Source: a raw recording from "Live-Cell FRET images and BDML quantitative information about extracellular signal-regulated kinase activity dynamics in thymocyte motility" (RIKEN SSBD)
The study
The authors use two-photon time-lapse imaging of mouse T-lineage cells carrying a nuclear ERK biosensor (Lck-EKAREV-NLS) to study ERK activity and thymocyte motility, in a lymph node, an explanted thymic lobe and thymic slices.

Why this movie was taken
It is one of several overlay recordings in which sorted thymocytes, with or without the MEK inhibitor U0126, were seeded onto unlabelled C57BL/6 thymic slices. Here they are CD4 single-positive cells without inhibitor; inhibitor movies were made on other dates. The region is medulla according to the paper, cortex in the archive title. Green is CFP + FRET, magenta red-channel autofluorescence, blue probably collagen second harmonic (channels inferred). Labelled cells are few, sometimes dim: smooth green discs about 5-7 µm across. Most signal is inferred to be host autofluorescence: white or magenta bodies (dendritic cells according to the paper) and green specks or clusters. Colour and brightness do not report ERK activity. Maximum projection of 11 planes 3 µm apart, so cells can enter or leave in depth; drift is uncorrected. 45 frames, about 30 s apart, 0-22 min; field 254 µm wide; no scale bar.

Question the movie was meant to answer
Do untreated CD4 single-positive thymocytes move within the slice, and if so, how?

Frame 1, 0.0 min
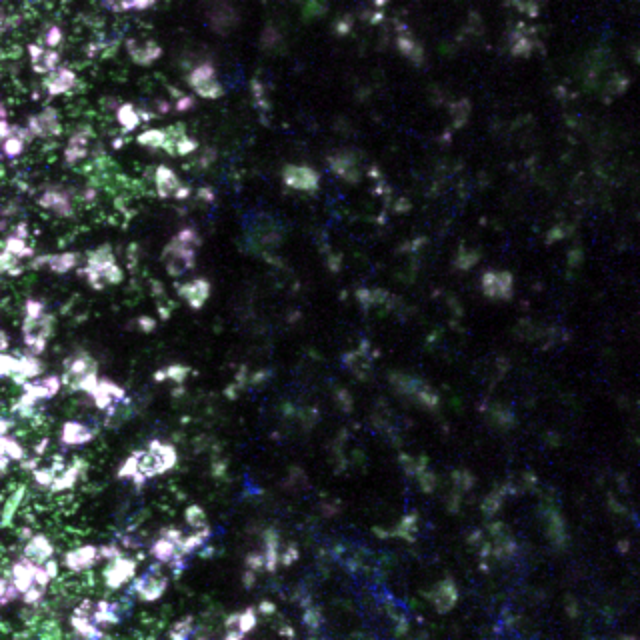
The system is a living thymic slice, in which unlabelled host tissue serves as the terrain for sorted CD4 single-positive thymocytes carrying a nuclear ERK biosensor. In the medulla, such cells normally crawl by actin-driven amoeboid movement, guided by chemokines such as CCR7 ligands. They scan epithelial and dendritic cells for self-antigen before they leave as mature T cells. T-cell receptor signalling activates ERK, and the study asks how ERK activity relates to motility. This untreated recording supplies the baseline: do the cells move, and do they roam, pause or stay confined?

At the start, host cells dominate. Large, irregular, granular autofluorescent bodies, dendritic cells according to the paper but possibly including macrophages, crowd one side among fine specks, while the other side holds fewer and dimmer ones. That contrast could mark a tissue boundary, or simply a tilted slice surface. One bright host cell surrounds a dark ring with a small core, perhaps a vacuole with engulfed material, though a single projection cannot prove uptake. Wispy signal, probably collagen, suggests capsule, septum or vessel sheath. Only a few small, faint, smooth discs in the sparse region are plausible thymocyte nuclei. Their identity is provisional, and one frame says nothing yet about movement.

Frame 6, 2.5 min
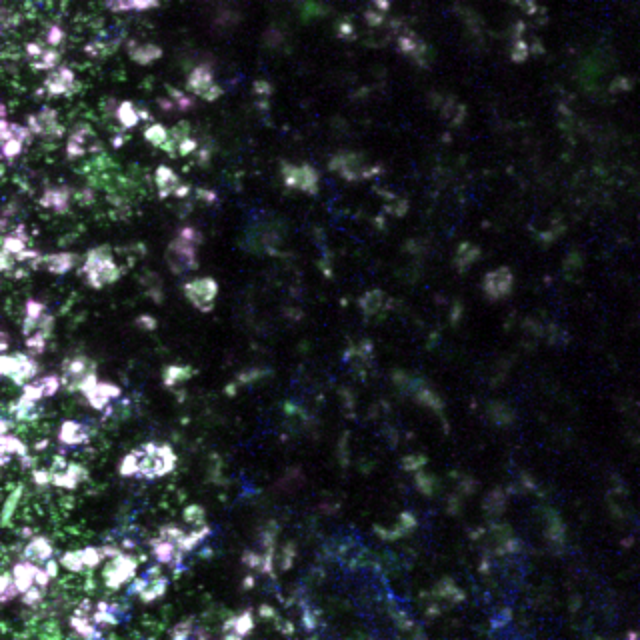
One thymocyte lingers beside a host cell in the sparse region. Its smooth nucleus, about 5 µm across and nearly free of red-channel autofluorescence, can be followed in every frame. It wanders about 11 µm along its path from 0 to 2.5 min (4-5 µm/min) yet ends only 5 µm from its start, partly overlapping the host cell's edge. Stretching and turning on the spot would fit a CD4 single-positive cell sampling one neighbour, although overlap in a projection cannot prove contact. A second disc, beside an elongated host cell, shifts about 5 µm in the first half minute and is then lost, perhaps by leaving the imaged depth.

Host cells are alive and reshaping, while most keep their places. In the sparse region, the elongated cell extends a thin, curved tail over about two minutes. At the edge of the crowded region, one flattened body becomes more compact and another rounds up and shifts by a few micrometres. The collagen and many neighbouring bodies stay put, so these are cell movements rather than slice drift. Actin remodelling probably drives them, as in dendritic cells and macrophages sampling their surroundings. The cell with the dark ring keeps its ring and core, which leaves uptake unproven.

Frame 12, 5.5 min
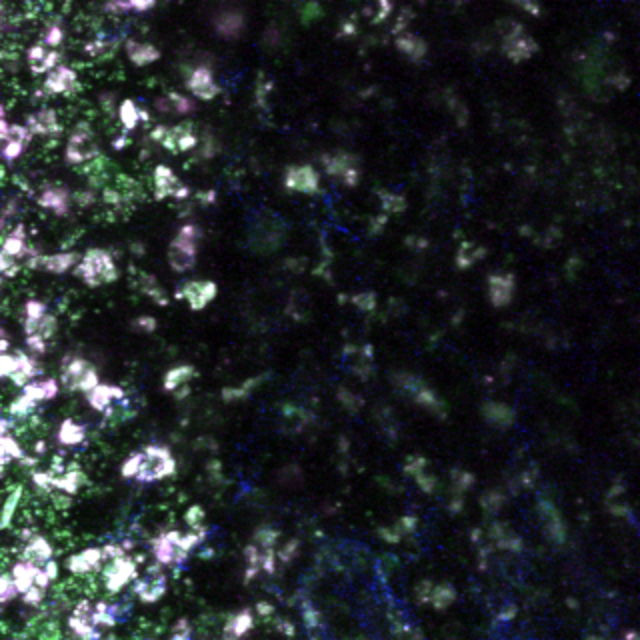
The lingering thymocyte now breaks into a run. Its nucleus covers about 9 µm in each half minute from 2.5 to 3.5 min, close to 18 µm/min, sliding past the host cell it had stayed beside. It reaches the field edge at 4.0 min, is cut off by it at 4.5 min and is then gone. Its disappearance is therefore an exit from view, not arrest or loss of signal. A slow phase of 4-5 µm/min followed by a fast, fairly straight one is the stop-and-go amoeboid pattern expected of a cell searching among antigen-presenting cells. What released it, loss of adhesion or a chemokine cue, is not visible here.

Host cells keep reshaping in place. The elongated cell that had put out a thin tail now has a shorter one, so the tail was probably a reversible probe rather than the start of migration. At the border of the crowded region, one bright cell puts out a short process by 5.5 min, and a neighbour changes from angular to more elongated. Cycles of actin protrusion and myosin contraction would explain this sampling without travel, although changes in depth could mimic some of it. The cell with the dark ring stays put with its ring visible; a lasting vacuole or an unstained nucleus would both fit.

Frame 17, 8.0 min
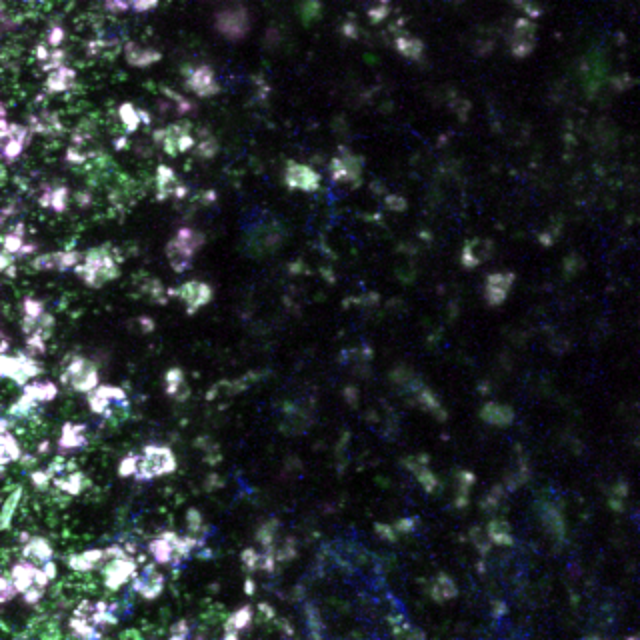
A motile thymocyte enters from the field edge at 6.0 min and can be followed in every frame. It emerges beside a bright, round host cell, advances about 8 µm by 6.5 min, slows to 4 µm, bends its course by 7.5 min and swings round again by 8.0 min. Its path of roughly 24 µm in two minutes averages 12 µm/min, with steps equivalent to 7-17 µm/min. Thymocytes that have passed positive selection are reported at 12-16 µm/min (PMC4528182), so this is ordinary crawling with frequent turns. It could be the cell that left at 4.5 min coming back, but it reappears about 20 µm away after a gap, so identity is open. Another disc, near the elongated sparse-region cell at 6.0 min, is lost within half a minute.

At the border of the crowded region, a flattened host cell contracts within about a minute into a compact, upright form and stays that way. Its tailed neighbour opens a loop at the free end from 6.5 min, reaching about 25 µm in length, while the tail holds its place as if anchored. Another host cell curls around a dark space by 7.5-8.0 min, perhaps embracing an unlabelled cell. The ringed cell and most neighbours hold position, so drift does not explain these changes; actomyosin remodelling probably does.

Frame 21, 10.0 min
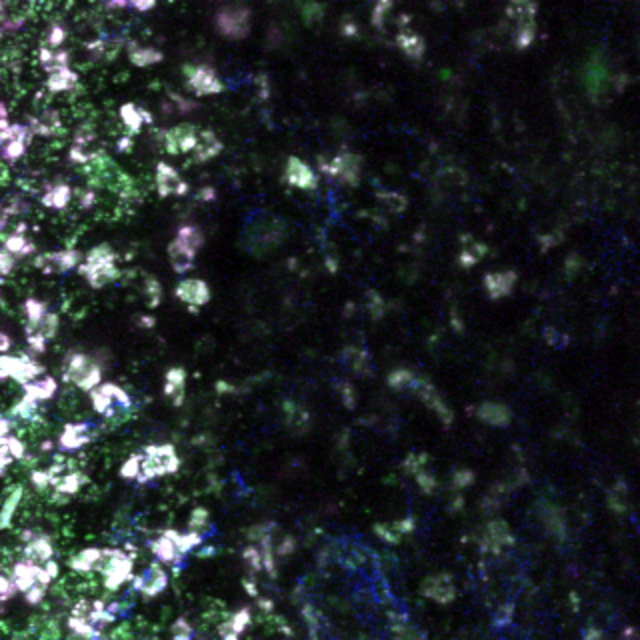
The thymocyte accelerates into its fastest run and then stops. Its nucleus advances about 9, 12 and 9 µm in the three half minutes from 8.0 to 9.5 min, a nearly straight 30 µm at about 20 µm/min, and then moves less than 1 µm by 10.0 min. The steps join smoothly and the disc looks alike before and after, so one cell explains the track; host neighbours barely shift, so drift is excluded. At the peak, 25 µm/min, the nucleus stretches to about 8 by 3 µm as it passes the edge of a bright host cell. Squeezing through a tight gap would do that, although movement during the depth scan would also smear it. Fast amoeboid runs separated by stops fit a CD4 single-positive cell surveying the medulla. The movement says nothing yet about ERK.

Host cells still probe in place. The elongated cell at the border loses its loop by about 8.5-9.0 min, briefly puts out a hook at 9.5 min and withdraws it, keeping its tail. The cell curled around a dark space holds that posture.

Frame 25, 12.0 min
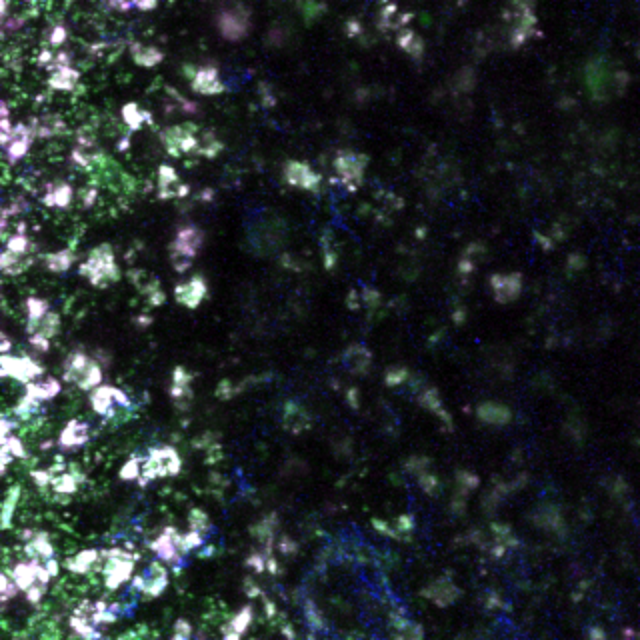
The paused thymocyte turns and sets off again. It shifts about 5 µm by 10.5 min, coming up against a dim host body, then reverses and runs back in steps of 9-10 µm per half minute through 12.0 min, about 20 µm/min. It remains identifiable at 11.0 min, fainter and broader, probably because it lies deeper or out of focus for a moment. A stop of about a minute, a brief approach to a neighbour and a reversal are what a cell sampling antigen-presenting surfaces would do, although neither contact nor signalling is visible. Since entering at 6.0 min it has travelled about 90 µm yet lies only 27 µm from its starting point, a winding search at a mean of 15 µm/min.

Host cells nearby keep their places, so tissue drift cannot account for this. The tailed border cell again rounds its end into a loop while keeping its tail, supporting repeated probing rather than migration. A two-pronged host cell in the crowded region closes its notch by 12.0 min. A dim granular body beside the ringed cell brightens from 10.5 min, probably by moving further into the imaged depth.

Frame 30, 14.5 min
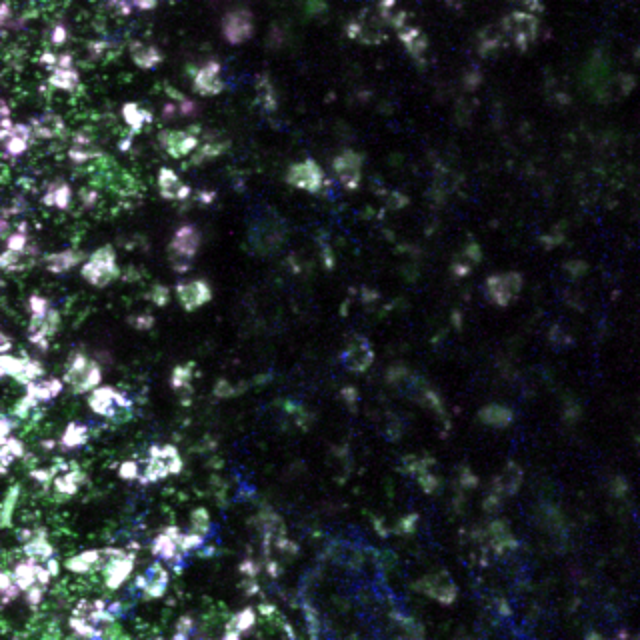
The thymocyte completes its run by leaving the field. It passes the granular host cluster without stopping and is cut off by the field edge at 12.5 min, after which it is gone. This is an exit by a moving cell, neither arrest nor capture by the cluster. No other smooth disc can be followed in the sparse region through 14.5 min, which suggests that labelled cells are rare here rather than stationary.

Host cells keep changing shape without travelling. Granular cells near that cluster arrange themselves around a dark space, and another spreads sideways by about 10 µm, mainly by 14.0-14.5 min. A pointed body beside the ringed cell becomes compact, while the ringed cell holds its place. Local protrusion and contraction probably drive this, since the collagen wisps barely shift. In the sparse region, a dim host body becomes a clear ring by 14.5 min, through either reshaping or a change in depth.

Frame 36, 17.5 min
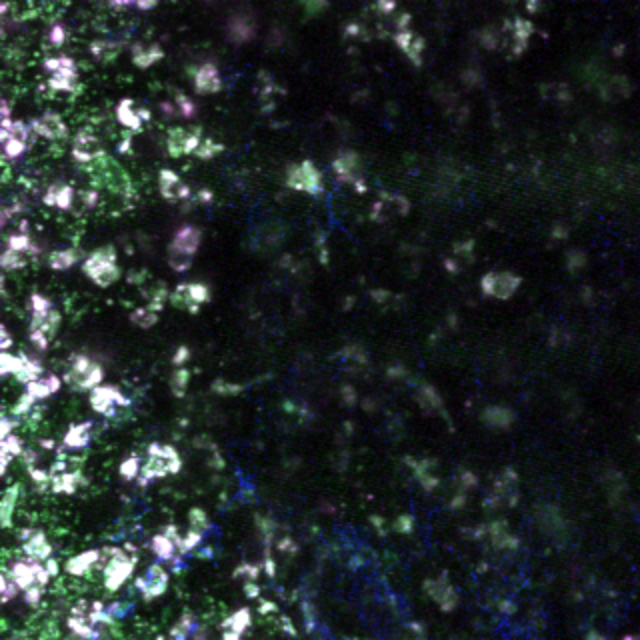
The seeded thymocytes give no track in this interval. No smooth disc keeps its identity for two successive frames in the sparse region, where earlier runners stood out clearly, so probably no bright labelled cell lies in that part of the imaged depth. Among the specks of the crowded region one could still be hidden, and at 17.5 min background noise rises in the sparse region. With the earlier runners gone across the field edge, this absence says nothing about arrest.

Host cells keep remodelling in place. At the border of the crowded region, one compact granular cell stretches to about 20 µm and narrows in the middle by 17.0-17.5 min, leaving two lobes. Actin protrusion with local actomyosin squeezing could do this, as when a cell threads between neighbours, but two overlapping cells moving apart would look the same. Its tailed neighbour has become slender, probably still probing. Nearby, granules come to outline a dark space from about 16 min, perhaps around an unlabelled cell, although a depth change could also reveal it. In the sparse region, the ring seen at 14.5 min is lost within a minute, so it was a transient shape or position in depth, not a stable vacuole.

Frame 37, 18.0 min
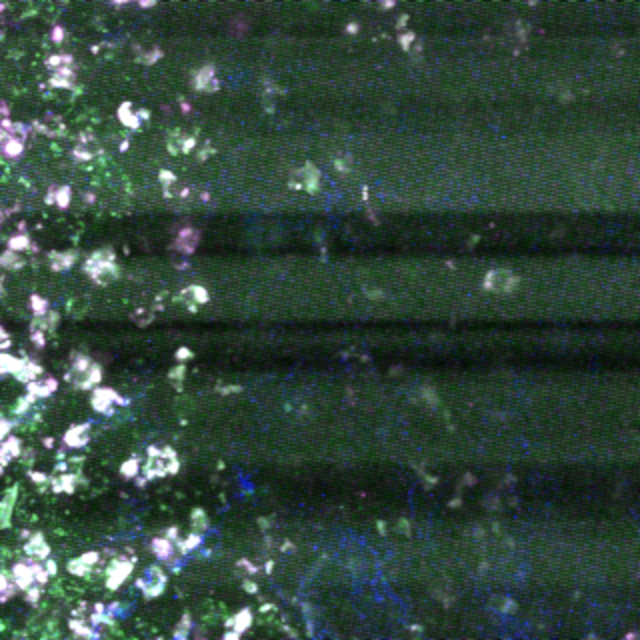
The host cells hold their places over this half minute, and nothing supports a tissue-wide response or a new thymocyte run. The veil across the slice comes in straight bands spanning both regions, so it is probably stray light or detector noise during scanning, not biosensor expression or ERK activity. It hides faint nuclei and thin processes, so the lack of a followable thymocyte disc says nothing about whether these cells have stopped.

Bright structures remain readable. The ringed cell keeps its position and dark centre, and the rounded bright body at its end keeps its shape, so no retraction is evident. The two-lobed cell at the border of the crowded region still has its lobes adjoining, so it has not visibly separated or recompacted. Its neighbour's tail is no longer visible, but withdrawal cannot be told from masking. A compact bright granule in the sparse region becomes a narrow streak about 2-3 µm away, possibly local host-cell rearrangement.

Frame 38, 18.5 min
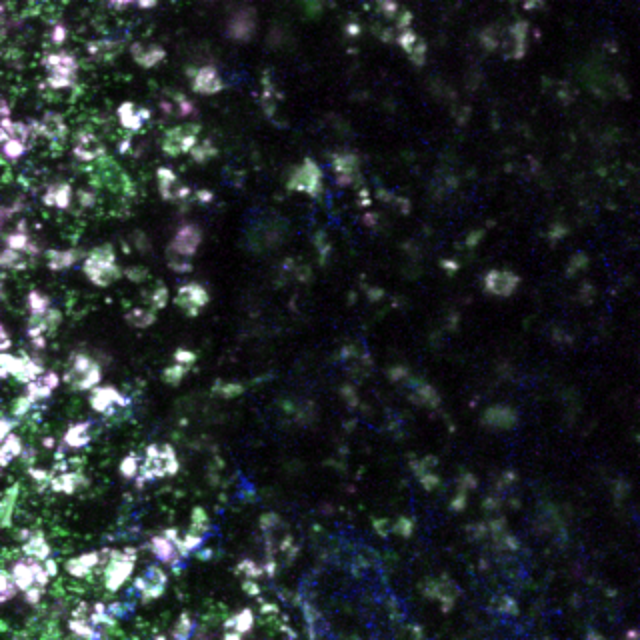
The host cells have kept their places through this half minute, and no new thymocyte run is evident. The veil has vanished while the bodies beneath it reappear where they were, so it was a recording disturbance and not a wave of reporter signal or a tissue response. The tail of the elongated host cell at the border is visible again, so its apparent loss at 18.0 min was probably masking, not withdrawal. The earlier "streak" now resolves into two adjacent granules in nearly the same place, which weakens my reading of local rearrangement.

The two-lobed border cell looks slightly more compact, its lower lobe shorter and broader, perhaps through actomyosin contraction. A host cell in the sparse region keeps its ring shape in place. A smooth oval body there is visible again where it lay before the disturbance. At roughly 13 by 8 µm it is too large for a typical thymocyte nucleus, and having kept its place since the start it behaves like resident tissue.

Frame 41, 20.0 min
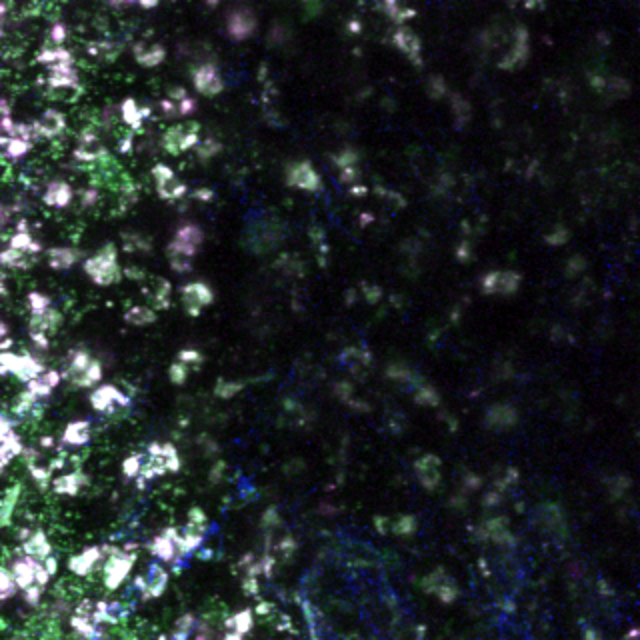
Host cells keep remodelling, and a few compact ones now shift locally, while the seeded thymocytes still give no convincing run. A faint, smooth disc about 5 µm across becomes discernible near the border of the crowded region at 19.5 min and stays within 1-2 µm at 20.0 min. It could be a thymocyte nucleus that paused after entering the imaged depth, but two dim frames cannot establish that.

In the sparse region, a small bright body moves about 6-7 µm toward its dimmer neighbour between 18.5 and 20.0 min. Its strong autofluorescence favours host material, perhaps carried by a cell process, over a thymocyte. The tailed border cell flares into a fork opposite its tail by 19.5-20.0 min, another probe from a fixed position, probably driven by actin. Its two-lobed neighbour flattens its upper lobe and the lobes look more distinct again, so the slight compaction noted at 18.5 min did not progress. The large smooth oval fades at 20.0 min, probably from a change in depth.

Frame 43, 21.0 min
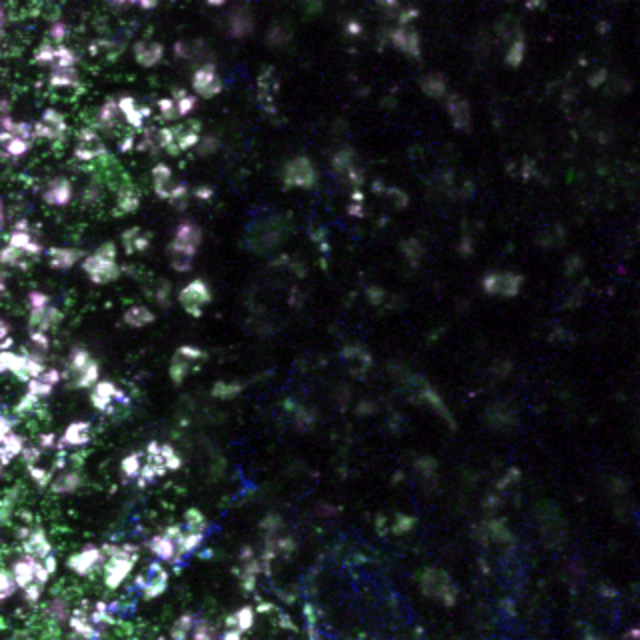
Host cells go on changing shape in place, while the seeded thymocytes again give no run. The faint disc near the border is not convincingly identifiable at 21.0 min, so its pause remains unconfirmed.

The two-lobed border cell regains a bridge between its lobes and broadens around a dark space. This favours one cell that had narrowed over two cells moving apart, with actin-driven spreading a likely cause. Its tailed neighbour loses the fork by 21.0 min but keeps its tail, another short-lived probe. In the sparse region, a host cell draws out into a slender, tapered form reaching about 20 µm, and another shortens from an arc to a compact body. Two small bright bodies also close from about 11 to 6 µm apart, perhaps as cargo or processes of host cells.

Several bodies fade while others emerge, including the large oval and the ringed sparse-region cell. A slight shift in tissue depth could explain these together, so they are not evidence of migration.

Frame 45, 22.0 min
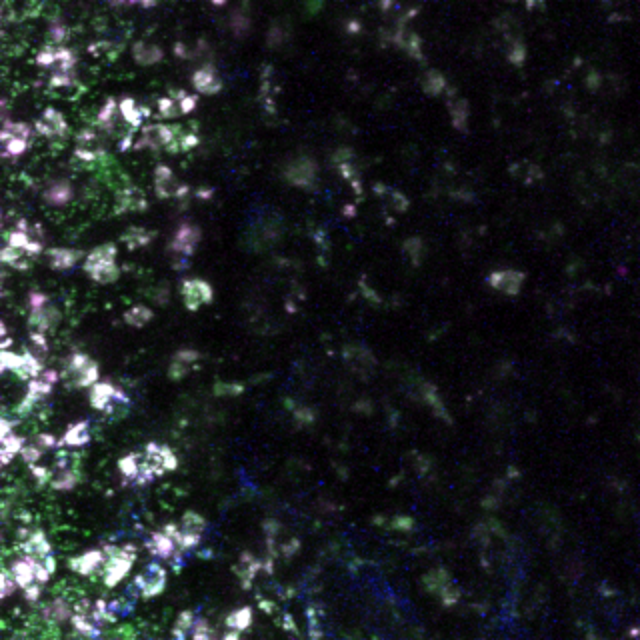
Host cells are still remodelling locally as the recording ends, and no seeded thymocyte makes a run. At the field edge in the crowded region, a smooth, rounded part about 6-7 µm across, low in red-channel autofluorescence, stands out within a larger irregular body and shifts only about 3 µm after 21.0 min. It has more red-channel signal relative to reporter channels than the earlier runners, so it could be a paused thymocyte or part of a host cell.

In the sparse region, a compact host body bends into an arc and then stretches to about 12 µm, probably by actin protrusion, while the slender tapered cell fades and looks shorter. The two small bright bodies move apart again, from about 5 to 10 µm, with the upper one now in a string of granules, which favours cargo within a host cell. The border cell dims and looks two-lobed again; signal falls across the whole slice in these minutes, so a depth shift may contribute to its changing bridge.

Overall, two tracks, 0-4.5 and 6.0-12.5 min, show untreated cells alternating slow or paused phases with runs near 20 µm/min. Two tracks, possibly of one returning cell, cannot establish how typical that is or link it to ERK.

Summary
CD4 single-positive thymocytes seeded on a thymic slice normally crawl by actin-driven amoeboid movement. In the medulla, chemokines guide them as they scan antigen-presenting cells. Unlabelled host cells, visible by autofluorescence, form their terrain.

Labelled cells were few, but two tracks in the sparse region could be followed frame by frame. The first cell lingered beside a host cell from 0 to 2.5 min, ending within 5 µm of its start, then ran at about 18 µm/min and left across the field edge by 4.5 min. The second entered at 6.0 min, turned, ran 30 µm from 8.0 to 9.5 min, stopped at 10.0 min, reversed at 10.5 min beside a dim host body and ran out of the field at 12.5 min. Other discs lasted one or two frames, and no later run could be followed.

Host cells remodelled in place throughout, probably by actin protrusion and myosin contraction. A tailed border cell formed loops, a hook and a fork between 6.5 and 21 min, while a neighbour became two-lobed by 17.5 min. Sideways drift stayed below about 1 µm. Dimming across the slice after 20 min suggests a depth shift or signal loss.

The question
The movie answers the question for a very small sample. Untreated CD4 cells move within the slice, by stop-and-go crawling with turns. The second track covers about 90 µm from 6.0 to 12.0 min but only 27 µm net, a winding path averaging 15 µm/min, with single steps from nearly zero to 25 µm/min. The first averages 7-8 µm/min, mixing 4-5 µm/min lingering with an 18 µm/min run. Reported speeds after positive selection are 12-16 µm/min (PMC4528182). Depth movement is not counted, so these are lower limits, and the two tracks could be one cell returning. After 12.5 min no usable track remains in the sparse region, which reflects exit and rarity rather than arrest; specks in the crowded region could hide cells. Population speed, directionality, tissue region, inhibitor effect and any link to ERK remain unanswered.

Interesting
1. A host cell probes from a fixed position. The tailed border cell repeatedly changes its free end while its tail stays put, perhaps sampling passing thymocytes. I am fairly sure of the shape changes and unsure of their purpose. Test with a dendritic-cell or macrophage reporter, labelled thymocytes and actin inhibition.

2. Host cells outline dark spaces. One ringed cell keeps dark gaps around a granular core from 0 to 22 min, although a bright body at its end rounds up and stands more apart after about 12 min; another ring, clear at 14.5 min, is lost within a minute. These could be nuclei, engulfed thymocytes or brief embraces; I am unsure which. Test with nuclear and membrane dyes, apoptosis markers and full z-stacks.

3. Thymocytes slow or turn beside host bodies. The first lingers next to a host cell before it runs, and the second reverses against a dim one within a minute of stopping. I am confident of the movements, but contact is only inferred from a projection and two cases could be chance. If antigen contact raises ERK and holds cells, the ERK signal should rise in the slow phases. Test with a labelled dendritic-cell reporter, z-resolved tracking at faster sampling, per-cell FRET ratios and the same measure with U0126.

